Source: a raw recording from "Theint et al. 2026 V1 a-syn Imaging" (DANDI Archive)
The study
Lewy body dementias involve alpha-synuclein aggregates in cortical neurons and impaired visual perception. The authors inject primary visual cortex (V1) of Thy1-jRGECO1a mice with alpha-synuclein pre-formed fibrils, which seed aggregates, or a control solution, and image the awake mice through a cranial window over the following months.

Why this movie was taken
It is one of many recordings of spontaneous or grating-evoked activity. Here the head-fixed mouse faces a black screen, 3 months after injection; no visual stimulus events are listed. The file does not say which injection it received. Two-photon imaging of upper-layer V1 shows jRGECO1a, a red calcium indicator that brightens when neurons and their processes fire; it does not report aggregates. Left: fluorescence, fixed contrast. Right: same field, dF/F against each pixel's 30th percentile in this clip, 0% (black) to +112% (white), spatially smoothed; faint flickering grain is photon noise. Pixels 1.1 µm. The 59.6 s clip (150 frames, 0.4 s apart, each averaging 4 raw frames) is an excerpt of a longer recording. Frames were rigidly aligned; motion in depth remains and bleaching is uncorrected.

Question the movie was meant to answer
Which neurons or processes are spontaneously active without visual stimulation, when, how often, and are events isolated or shared across the field?

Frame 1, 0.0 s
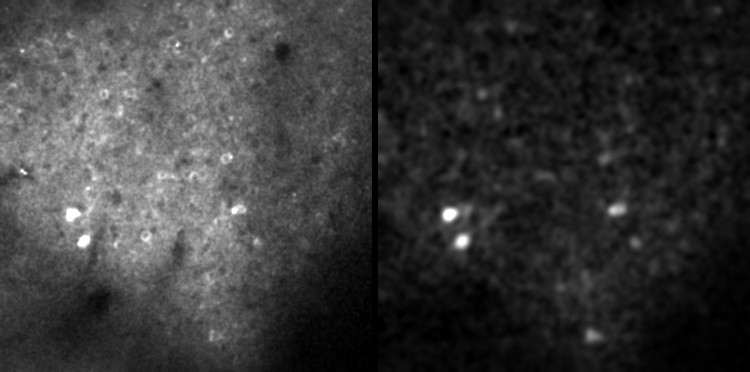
This is upper-layer V1 in an awake mouse: excitatory neurons embedded in a dense neuropil of dendrites and axons. The Thy1 promoter drives jRGECO1a mainly in pyramidal neurons. Spikes open voltage-gated calcium channels, calcium binds the sensor, and fluorescence rises quickly. In visual cortex of Thy1-jRGECO1a mice under anaesthesia the signal halves within about 110 to 180 ms of a response peak [PMC6181368], so a cell that stays bright over several of these 0.4 s frames is probably still firing. Several resting somata appear as rings because the indicator is kept out of the nucleus, and the dark gaps are probably blood vessels blocking or excluding signal.

With only a black screen, activity must come from recurrent cortical input, thalamus and signals tied to arousal or movement. The recording asks whether such events stay in single cells or recruit the population. Seeded alpha-synuclein could alter that balance, but this mouse's injection is unknown and aggregates are not visible.

The clip opens on shared activity that only a few cell bodies express strongly. Two neighbouring somata are at the top of the dF/F scale, so they are probably firing or have just fired a burst. A third, distant cell is moderately elevated, and a few others weakly. Most somata stay near baseline, yet the neuropil is about 14% above its own baseline in every part of the field, which looks dim only because the display runs to 112%. Dendrites and axons are therefore active together while most somata are not. One frame cannot show how this began.

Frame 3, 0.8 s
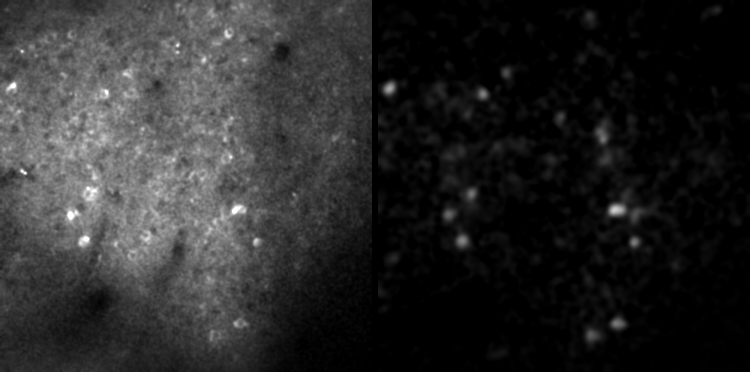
A field-wide neuropil event dies away while strong firing passes from one small set of somata to another rather than spreading across the field. By 0.4 s the upper cell of the bright pair is already fading while its neighbour stays bright, so the two are not in step: calcium is probably being cleared in the first while the second fires longer or decays from a later burst. At the same time the distant, moderately elevated cell reaches the top of the scale, a nearby small soma jumps from weak to the top, and a cell at the field's edge appears. These rises within one frame are probably fresh bursts, with no spatial order suggesting a travelling wave.

By 0.8 s the pair and the small soma have dimmed, and the neuropil has dropped from about 14% through 10% to under 2% above baseline. Small calcium-insensitive puncta keep their contrast within about 10%, so focus has changed only slightly and falling calcium probably accounts for most of the dimming. The distant and edge cells hold their signal longer, which suggests they are still firing. A cell newly visible beside the pair at 0.8 s is probably a late, separate burst.

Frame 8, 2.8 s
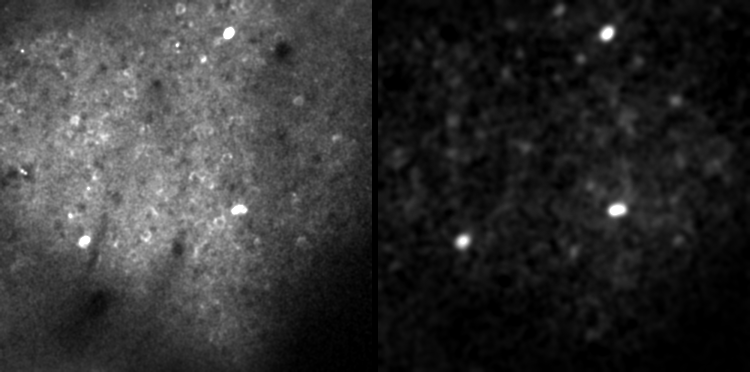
The network falls nearly silent, then starts a new shared event. By 1.6 s most of the earlier active somata have faded to near baseline and the neuropil is at its own baseline, consistent with calcium clearance across the field. Only the distant cell stays moderately elevated, probably through continued low-rate firing, because indicator decay alone should have erased its signal.

At 2.4 s one member of the original pair jumps to the top of the scale within one frame, while its partner stays quiet, so the two are not obligatorily coupled. The distant cell returns to near the top in the same frame, and at 2.8 s a third soma, far from both, flares. These steep rises are probably new bursts. Their onset within 0.4 s suggests shared drive, and no wavefront links them.

The neuropil supports that reading: it climbs about 4% at 2.4 s and a further 6% at 2.8 s, across the field, reaching 9% above baseline. This probably reflects many dendrites and axons being active together. Most somata still do not join in.

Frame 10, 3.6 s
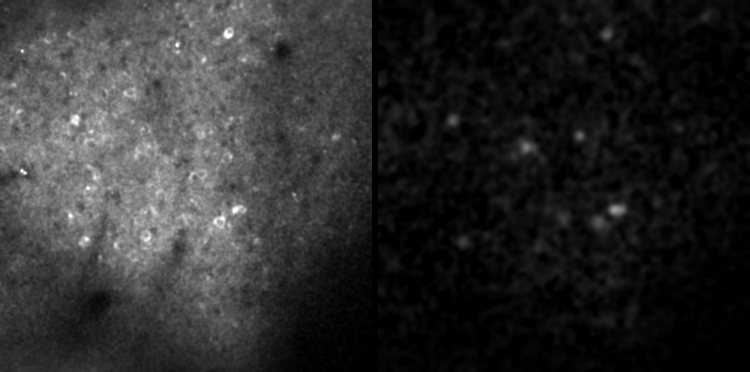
Strong firing turns over again while the shared neuropil event peaks and begins to fade. By 3.2 s two of the three strongly active somata, far apart, are already falling, one steeply, while the third stays high. In the same frame a soma right beside that third cell flares, along with two others well away from it. These are probably fresh bursts in neurons that were weak or at baseline 0.4 s earlier, so a second small group follows the first with no ordered spread. The soma beside the third cell shows tapering corners, as a pyramidal cell body would.

The neuropil reaches about 10% above baseline at 3.2 s, in nearly every part of the field, then halves by 3.6 s. The population did share an event, but it is carried mainly by dendrites and axons and only sparsely by somata.

By 3.6 s nearly all of the active somata are fading, and only one or two others are weakly elevated. Several fading cells, including the newly flared neighbour, are now crisp rings around dark nuclei. They are still in the imaging plane, so their dimming is falling calcium rather than loss of focus.

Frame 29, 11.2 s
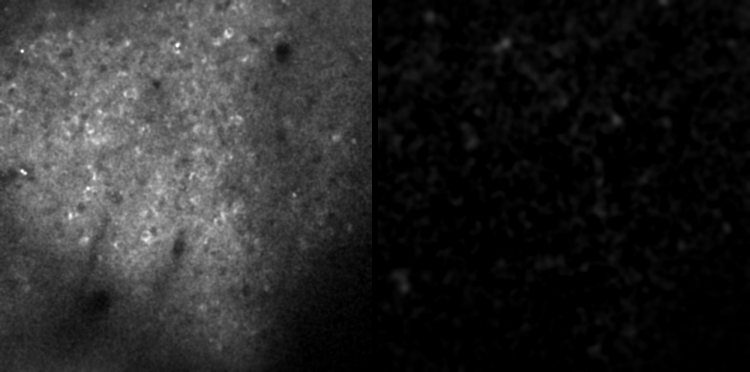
Firing concentrates in two far-apart neurons that repeatedly burst together, and then the field goes almost quiet. At 4.4 and 4.8 s the distant cell and its neighbour are moderately elevated with a few scattered cells. At 5.2 s the lower cell of the original pair leaps from baseline to the top of the scale as the distant cell does the same, while that neighbour falls back, so adjacency does not enforce shared firing but distance does not prevent it. Both leaders stay near the top through 6.4 s, longer than indicator decay allows, so they probably keep firing; two more somata join briefly at 6.4 s.

Both are dim by 7.2 s, when the neuropil also dips. The lower pair cell bursts again at 7.6 s, with the distant cell following at 8.0 s, and again at 10.0 and 10.4 s, weaker each time. That cell therefore re-fires every 2.4 to 2.8 s, mostly with the distant cell, which points to common input rather than independent bursting. At 8.4 s about seven other somata rise weakly. A faint oblique streak at 8.8 s is probably an active dendrite or axon, since no nearby soma is bright.

At 11.2 s no soma stands out, and the neuropil stayed within about 6% of baseline throughout.

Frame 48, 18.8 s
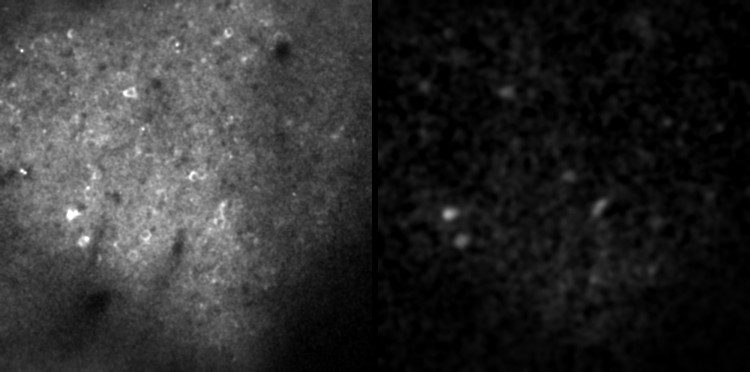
After a near-silent spell, the network recruits about ten scattered neurons, then narrows to a few recurrently active ones. One soma rises modestly at 12.4 s, and almost none stand out at 13.6 s. At 14.8 s the lower cell of the original pair bursts with two far-off somata, and by 15.2 s about ten somata are weakly to moderately elevated, including both members of the pair. At 15.6 s three or four different cells lead. Shared recurrent or arousal-related input could explain this clustering, but most cells stay out and participants change from frame to frame.

The pair falls by 16.0 s and rises again together at 16.4 s. It fades by 17.2 s; the upper cell alone is up at 17.6 and 18.0 s, and both rise together at 18.8 s. Repeated joint onsets suggest partly shared drive. A soma across the field stays active from 16.4 s, its signal becoming elongated at 18.4 and 18.8 s, perhaps by including a proximal dendrite.

The neuropil is raised by only about 4 to 7% at 15.2, 16.4 and 18.8 s, and is at baseline at 13.6 and 17.6 s. It rises when more somata are active, so weak diffuse synaptic and dendritic activity is the likely cause.

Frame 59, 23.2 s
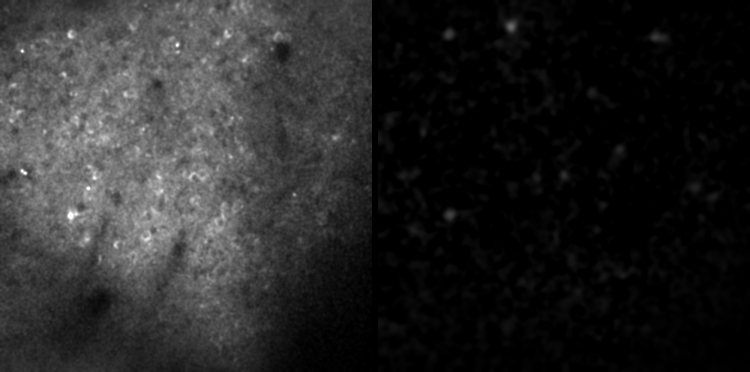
One neuron keeps firing in repeated bursts while its companions change, and the population then quiets again. The upper cell of the neighbouring pair dims through 19.6 s, nears baseline at 20.4 s, then climbs to the top of the scale at 21.2 s, probably from a new burst, before it falls by 22.0 s. Its partner is active at 19.2 s, is nearly gone by 19.6 s and does not rejoin. The partner's faint ring stays in the plane, so this silence is real and the shared drive to the pair must be intermittent.

Elsewhere, participation lasts only briefly. A central soma leads at 19.6 s, and a different one nearby flares at 20.4 s and has lost about three quarters of its signal by 20.8 s. That is what a short burst should look like with this indicator, which halves in under 0.2 s in such mice [PMC6181368]. The elongated soma flickers weakly around 22.0 to 22.8 s, suggesting recurrent activity.

The neuropil rises to about 8% above baseline at 20.0 to 20.8 s, when several somata are up, and returns to baseline by 21.6 s. At 23.2 s, three separated somata rise modestly with the pair cell.

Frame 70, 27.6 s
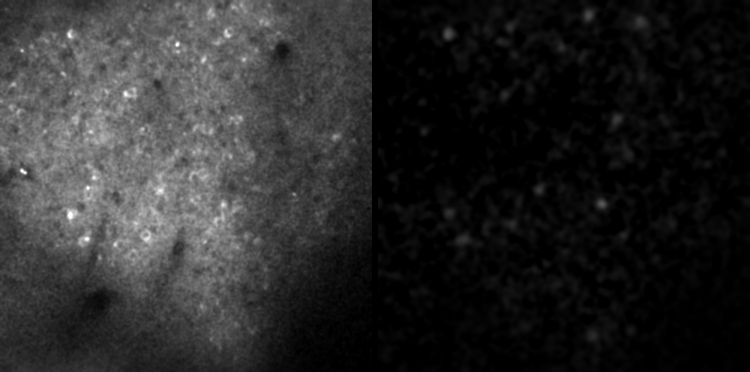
The network falls almost silent, then the upper cell of the familiar pair fires a sustained series of bursts with changing partners. One ring-shaped soma is up at 23.6 s, and at 24.0 and 24.8 s only scattered weak signals remain. At 25.2 s the upper pair cell rises together with a soma near the top of its side of the field and a central one; the first partner fades by 25.6 s while the central one peaks. The upper pair cell stays high at 26.0 s, which its fast indicator would not do without continued firing.

At 26.4 s it climbs close to the top of the scale and its lower partner, silent for about six seconds, bursts with it. Both drop by 26.8 s, when two other somata are bright, one of them the ring seen at 23.6 s. That ring's outline remains at 27.6 s although its dF/F is low, so its calcium has cleared while the cell is still in the plane.

The neuropil sits at baseline at 25.2 to 26.0 s and only 2 to 3% above it from 26.4 s. These bursts stay within small groups, with no ordered spread.

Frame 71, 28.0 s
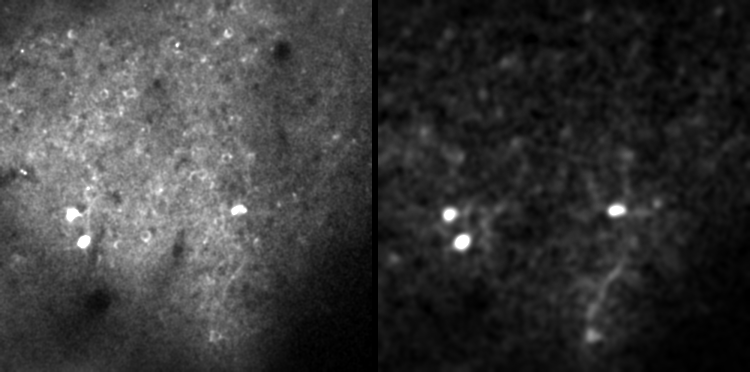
The population switches on within one 0.4 s step, in the most abrupt event of this stretch. Two neighbouring somata and a third far across the field go from near baseline to the top of the dF/F scale, and all three saturate in raw fluorescence. The pair was already visible at 27.6 s, so refocusing does not explain their rise; strong bursts with large calcium entry probably do. In the same step the neuropil jumps from about 2% to 14% above baseline in every part of the field. Small static puncta do not brighten with it and keep their contrast, so neither a change in excitation nor a depth shift explains it. Dendrites and axons are probably being driven together, by recurrent input or an arousal signal, while most somata stay out. In other V1 recordings, too, neuropil is coherent over 200 µm while single cells are far less so [PMC5519560].

Individual processes also light up. A tapered, probably pyramidal soma becomes moderately bright below a long process running toward the distant bright cell. Back-propagating spikes may be loading a dendrite with calcium, though its owner is uncertain because no continuous link to the bright soma is visible. A short extension leaves the upper pair cell, probably its proximal dendrite. Firing order within the frame is unresolved.

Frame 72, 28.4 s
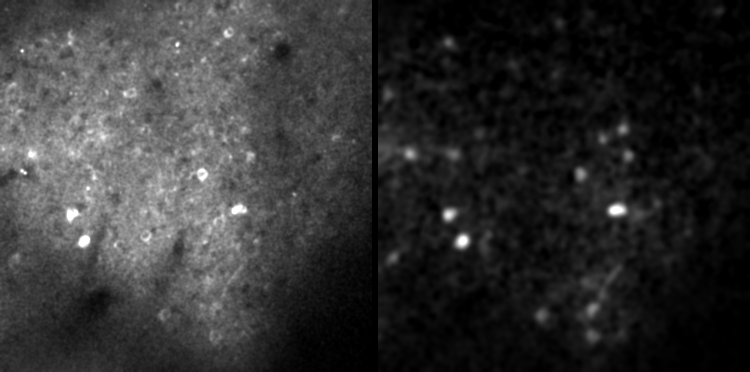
The shared event broadens at the level of cell bodies while the neuropil is already fading. The distant soma and the lower cell of the neighbouring pair stay near the top of the dF/F scale, while the upper cell is beginning to fade, so calcium clearance probably already outweighs new entry there. More than ten other scattered somata are now weakly to moderately elevated. They appear on several sides at once, which fits common recurrent or arousal-related drive better than spread from the three strong cells.

The neuropil falls from about 14% to 8% above baseline as these somata appear. A bright central ring stands out strongly; its outline was already faintly in the plane 0.4 s earlier, and small static structures keep their contrast, so it and the others are probably firing late rather than drifting into focus. The field-wide drive thus seems to come first, with some cells reaching their largest calcium signal one frame afterwards.

The upper part of the long process stays as bright as before, with a separate bright spot near its far end, so its calcium outlasts the neuropil peak. The tapered soma beside it dims to a ring, probably through calcium clearance.

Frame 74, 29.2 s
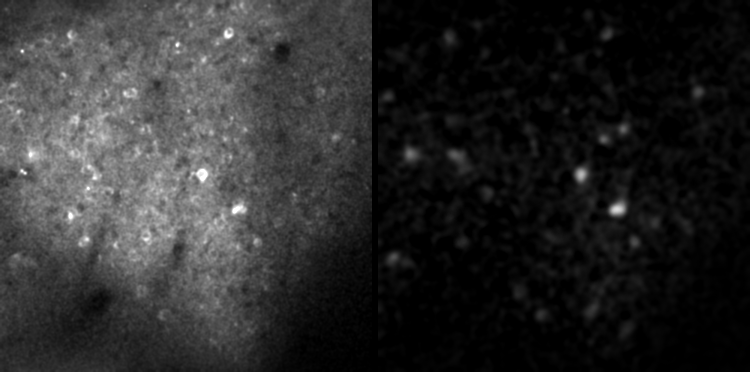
The shared burst breaks up, leaving two neurons as its main active members. The neighbouring pair falls together, to weak or moderate by 28.8 s and near baseline by 29.2 s. Each step leaves about a third to a half of the previous signal, a drop that the end of firing and fast calcium clearance can explain. Small remnants of both cells remain visible in the plane.

The central ring-shaped soma instead brightens further at 28.8 s, while the pair fades, and dims only slightly afterward, so it fired later than the leaders. The distant strong soma dims but holds its signal through 29.2 s, probably through continued firing that offsets clearance.

Most other recruits weaken, and the long process fades over two frames until barely detectable by 29.2 s, as falling dendritic calcium would produce. The neuropil declines smoothly too, from 6% at 28.8 s to 3% above baseline at 29.2 s. The field-wide event therefore lasted little more than a second in dendrites and axons, while a few somata kept firing beyond it, without ordered spread.

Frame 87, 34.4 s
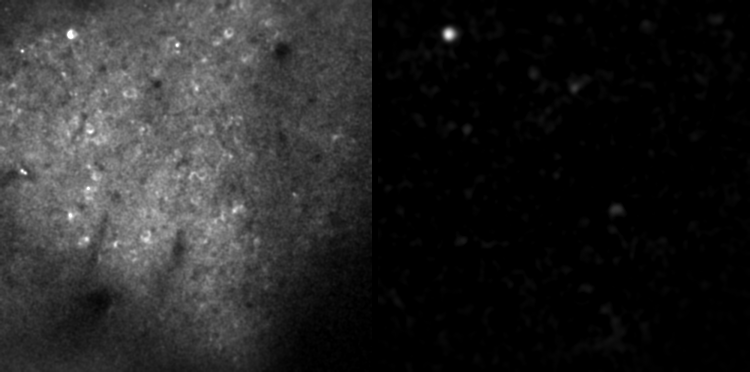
The network quiets, except for one persistent neuron, then builds small, widely spaced groups. At 29.6 s a soma near the top of the field and the lower pair cell rise together briefly, while the central ring-shaped soma has already dropped most of the way to baseline, as expected once its burst ends. The distant soma that led the 28 s event instead declines unevenly through 32.0 s. The indicator clears far faster than this, so the cell is probably still firing at a low rate. A soma above the pair flares alone at 30.4 s.

The distant soma bursts at 32.8 s with one separate cell, dips at 33.2 s, and bursts again at 33.6 s. In that last step the lower pair cell and the soma near the top of the field also jump to the top of the scale, from near baseline and from weak. All three lie far apart, so common input is likelier than local spread. The upper pair cell stays low although its outline is in the plane, so the burst it shared at 28 s did not reflect fixed coupling.

By 34.4 s the lower pair cell and the distant soma have dropped, while the third cell, after a dip at 34.0 s, is bright again from a further burst. The neuropil stays within about 5% of baseline throughout.

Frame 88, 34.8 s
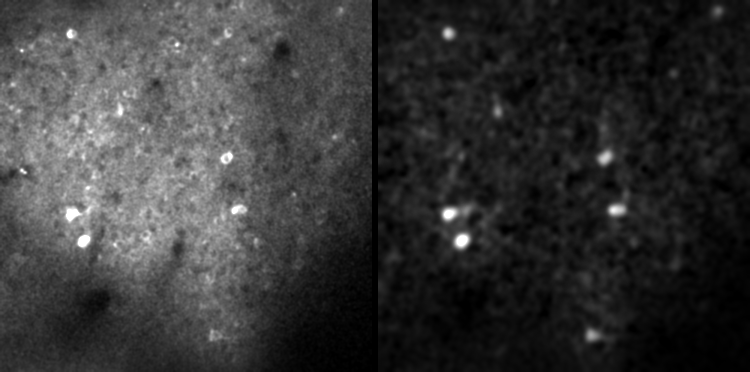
A second field-wide event switches on within one 0.4 s step. Two neighbouring somata, the pair from 28 s, jump from near baseline to the top of the dF/F scale, and both saturate across the whole cell body in raw fluorescence. Their outlines were already faintly in the plane at 34.4 s, so strong bursts explain the rise. Their renewed joint firing suggests intermittent shared drive, despite their separate activity at 33.6 s.

The neuropil leaps from slightly below baseline to about 13% above it, in every part of the field. Static puncta keep their contrast, so this is probably calcium in many dendrites and axons driven together, as at 28 s, not a depth shift.

Two somata across the field also rise strongly, one of them already weakly elevated. The other is a ring that had sunk into the surrounding neuropil at rest. A distant tapered cell and a smaller one rise moderately. The previously dominant soma dims slightly, so it does not follow the common drive. A short extension beside the upper pair cell brightens sharply, continuous with the soma, and is probably its proximal dendrite. Most somata remain quiet, with no resolvable firing order.

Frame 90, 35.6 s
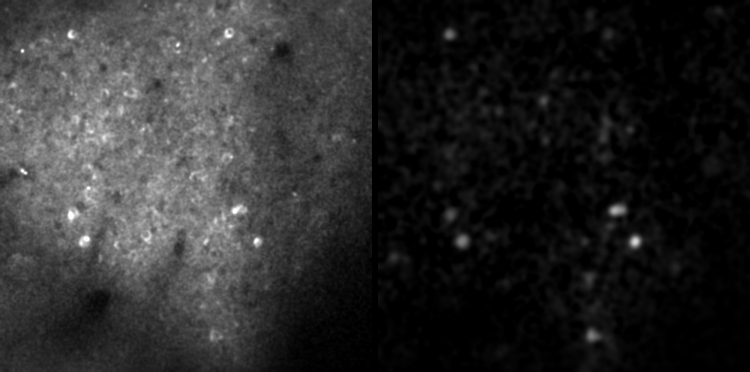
The shared burst winds down, but its members switch off at different times and one neuron joins late. The neighbouring pair fades in step: the upper cell dims first, at 35.2 s, and by 35.6 s both are weak to moderate. Their outlines remain in the plane, so ending bursts and calcium clearance explain the fall. The extension beside the upper cell loses about half its signal by 35.2 s and most of it by 35.6 s, ahead of the soma at first, as a thin proximal dendrite with a high surface-to-volume ratio would.

Across the field, one recruit drops steeply while the other peaks at 35.2 s. A soma next to that second cell, barely visible at 34.8 s, rises over two frames to become the brightest by 35.6 s. This stepwise climb fits later or continued firing. The tapered cell holds a modest signal.

The neuropil falls from about 13% to 7% and then 3% above baseline, so the field-wide part of the event again lasts about a second. Several weak recruits near the smaller cell appear at 35.2 s and vanish by 35.6 s, probably firing briefly as the common drive ends. The staggered timing argues for a shared trigger with cell-specific responses, without ordered spread.

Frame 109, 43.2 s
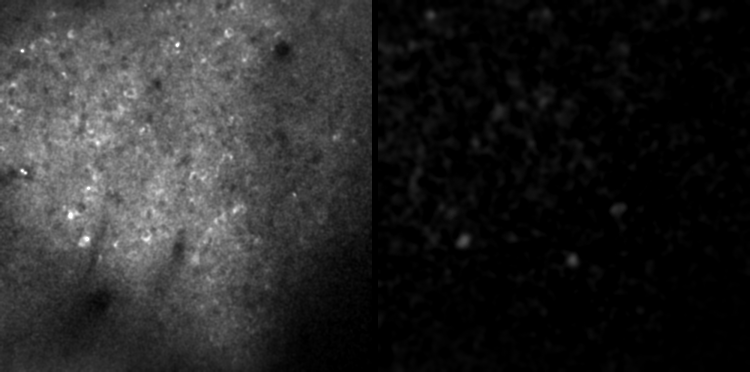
After a weaker field-wide rise, firing narrows to three recurrent neurons that keep regrouping before the network quiets. At 36.8 s the neuropil jumps about 9% in every part of the field, from slightly below baseline, as the lower cell of the familiar pair and the across-field cell burst and the upper pair cell rises weakly. Activity with the lower cell outlasts this: the across-field cell stays bright from 36.8 to 39.6 s, so it probably keeps firing. Its late-joining neighbour flickers weakly to moderately between 37.2 and 38.0 s. A soma at the field's edge flares separately at 36.0 and 38.0 s.

The lower cell falls by 38.0 s, then reaches the top again at 39.2 s together with the across-field cell, while the upper cell stays out. At 40.4 s it returns to the top with the upper cell at moderate strength and a soma near the top of the field, and this trio rises again at 42.8 s. The lower cell thus joins different partners on different bursts, so the shared drive is selective.

Its ring only dims between bursts and does not leave the plane, so the pauses at 38.0 and 42.0 s are probably real. All are weak by 43.2 s, and the neuropil is near baseline.

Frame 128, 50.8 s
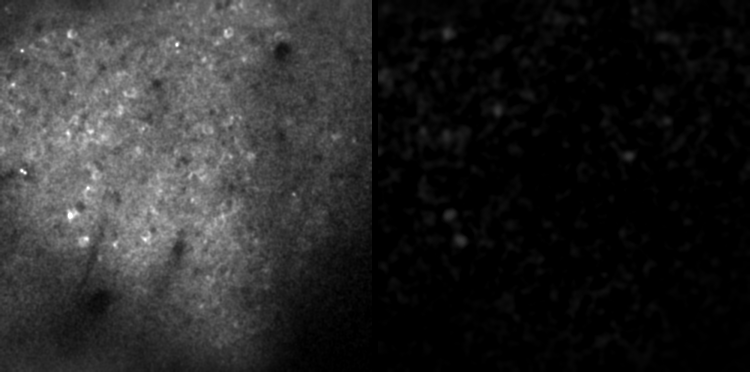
The network stays almost silent for several seconds, then fires another abrupt, selective burst. The lower cell of the familiar pair and the across-field cell brighten together at 44.0 s, and only the lower one is still strong at 44.4 s. By 45.6 s the lower cell's ring is only faint, consistent with its calcium having cleared. One soma near the pair is moderately active at 47.2 s. At 47.6 s the neuropil rises to about 7% above baseline across nearly all of the field, with half a dozen scattered somata weakly or moderately up and the pair silent. So a diffuse event need not recruit the usual leaders.

At 49.2 s both pair cells, a soma far across the field and one near the top of the field rise together, and by 49.6 s the first three reach the top of the scale. The pair's joint bursts at 28.0, 34.8 and 49.6 s support recurring but irregular shared drive, since each cell also appears alone. The across-field cell seen at 44.0 s barely joins in. A faint strand beside the upper pair cell may again be its proximal dendrite.

By 50.8 s all three are weak, with the pair's outlines still in the plane, so calcium has cleared. The neuropil reaches only 4% above baseline at 49.6 s, so this burst stays selective.

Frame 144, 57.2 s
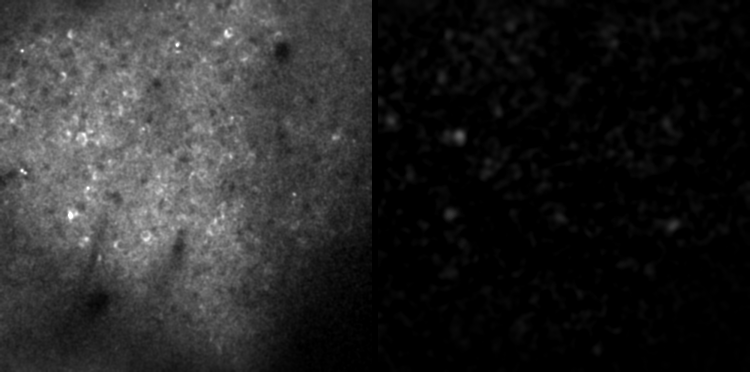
Firing returns as small, alternating groups, and the familiar pair bursts often. The upper cell, with the lower one weaker, rises at 51.2 s. At 51.6 and 52.0 s a soma above the pair flares, joined at 52.0 s by a second, well-separated cell, while the pair is quiet. By 52.8 s both are dim and the lower pair cell is strong with the upper one weak to moderate. At 54.0 s four different scattered somata are elevated and the pair drops out. It returns at 55.2 s with the upper cell leading, both are near the top at 55.6 s, and at 56.0 s the lower cell leads. The upper cell is strong once more at 56.8 s. This switching suggests separately timed bursts within a shared active period.

The pair's outlines dim at 52.0 and 54.0 s but remain in the plane, so these gaps are probably real pauses.

At 56.0 s about six other somata join at weak to moderate levels, including a tapered, probably pyramidal one, consistent with loosely shared drive. By 57.2 s most have dimmed, leaving one weakly active soma above the pair. The neuropil stays within about 3% of baseline throughout, so this cell-level activity runs without a field-wide event.

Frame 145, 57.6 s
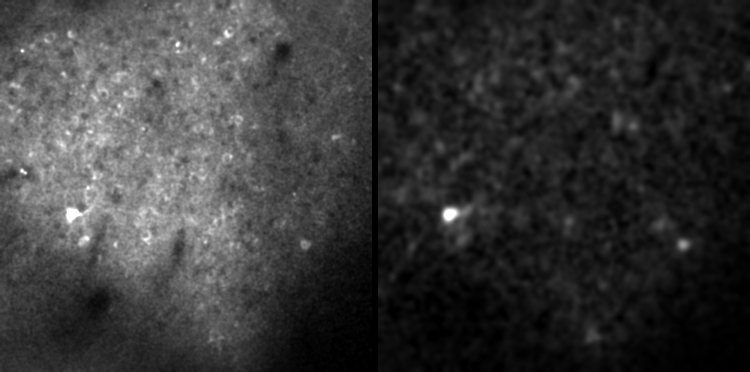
A field-wide event switches on again, but this time only one of the usual leaders fires hard. Within 0.4 s the upper cell of the familiar pair goes from weakly active to the top of the dF/F scale and saturates across its soma in raw fluorescence. The cell was already in the plane at 57.2 s, so a strong burst explains it. The lower cell's outline is visible in both frames but its rise is small, so the pair's coupling is selective.

The neuropil jumps from baseline to about 14% above it, in every part of the field, matching the events at 28.0 and 34.8 s in size and speed. Static puncta keep their contrast, so a depth shift does not explain it; dendrites and axons are probably driven together. The distant cell that joined both earlier events stays out. A similar diffuse drive can therefore recruit different somata each time.

The short extension beside the upper cell brightens again, now continuous with the soma. This strengthens the proximal-dendrite reading, with back-propagating spikes probably loading it with calcium.

Across the field, a soma previously too dim to discern becomes a moderately bright ring, and a tapered cell rises weakly, probably with the same drive. Most somata stay quiet.

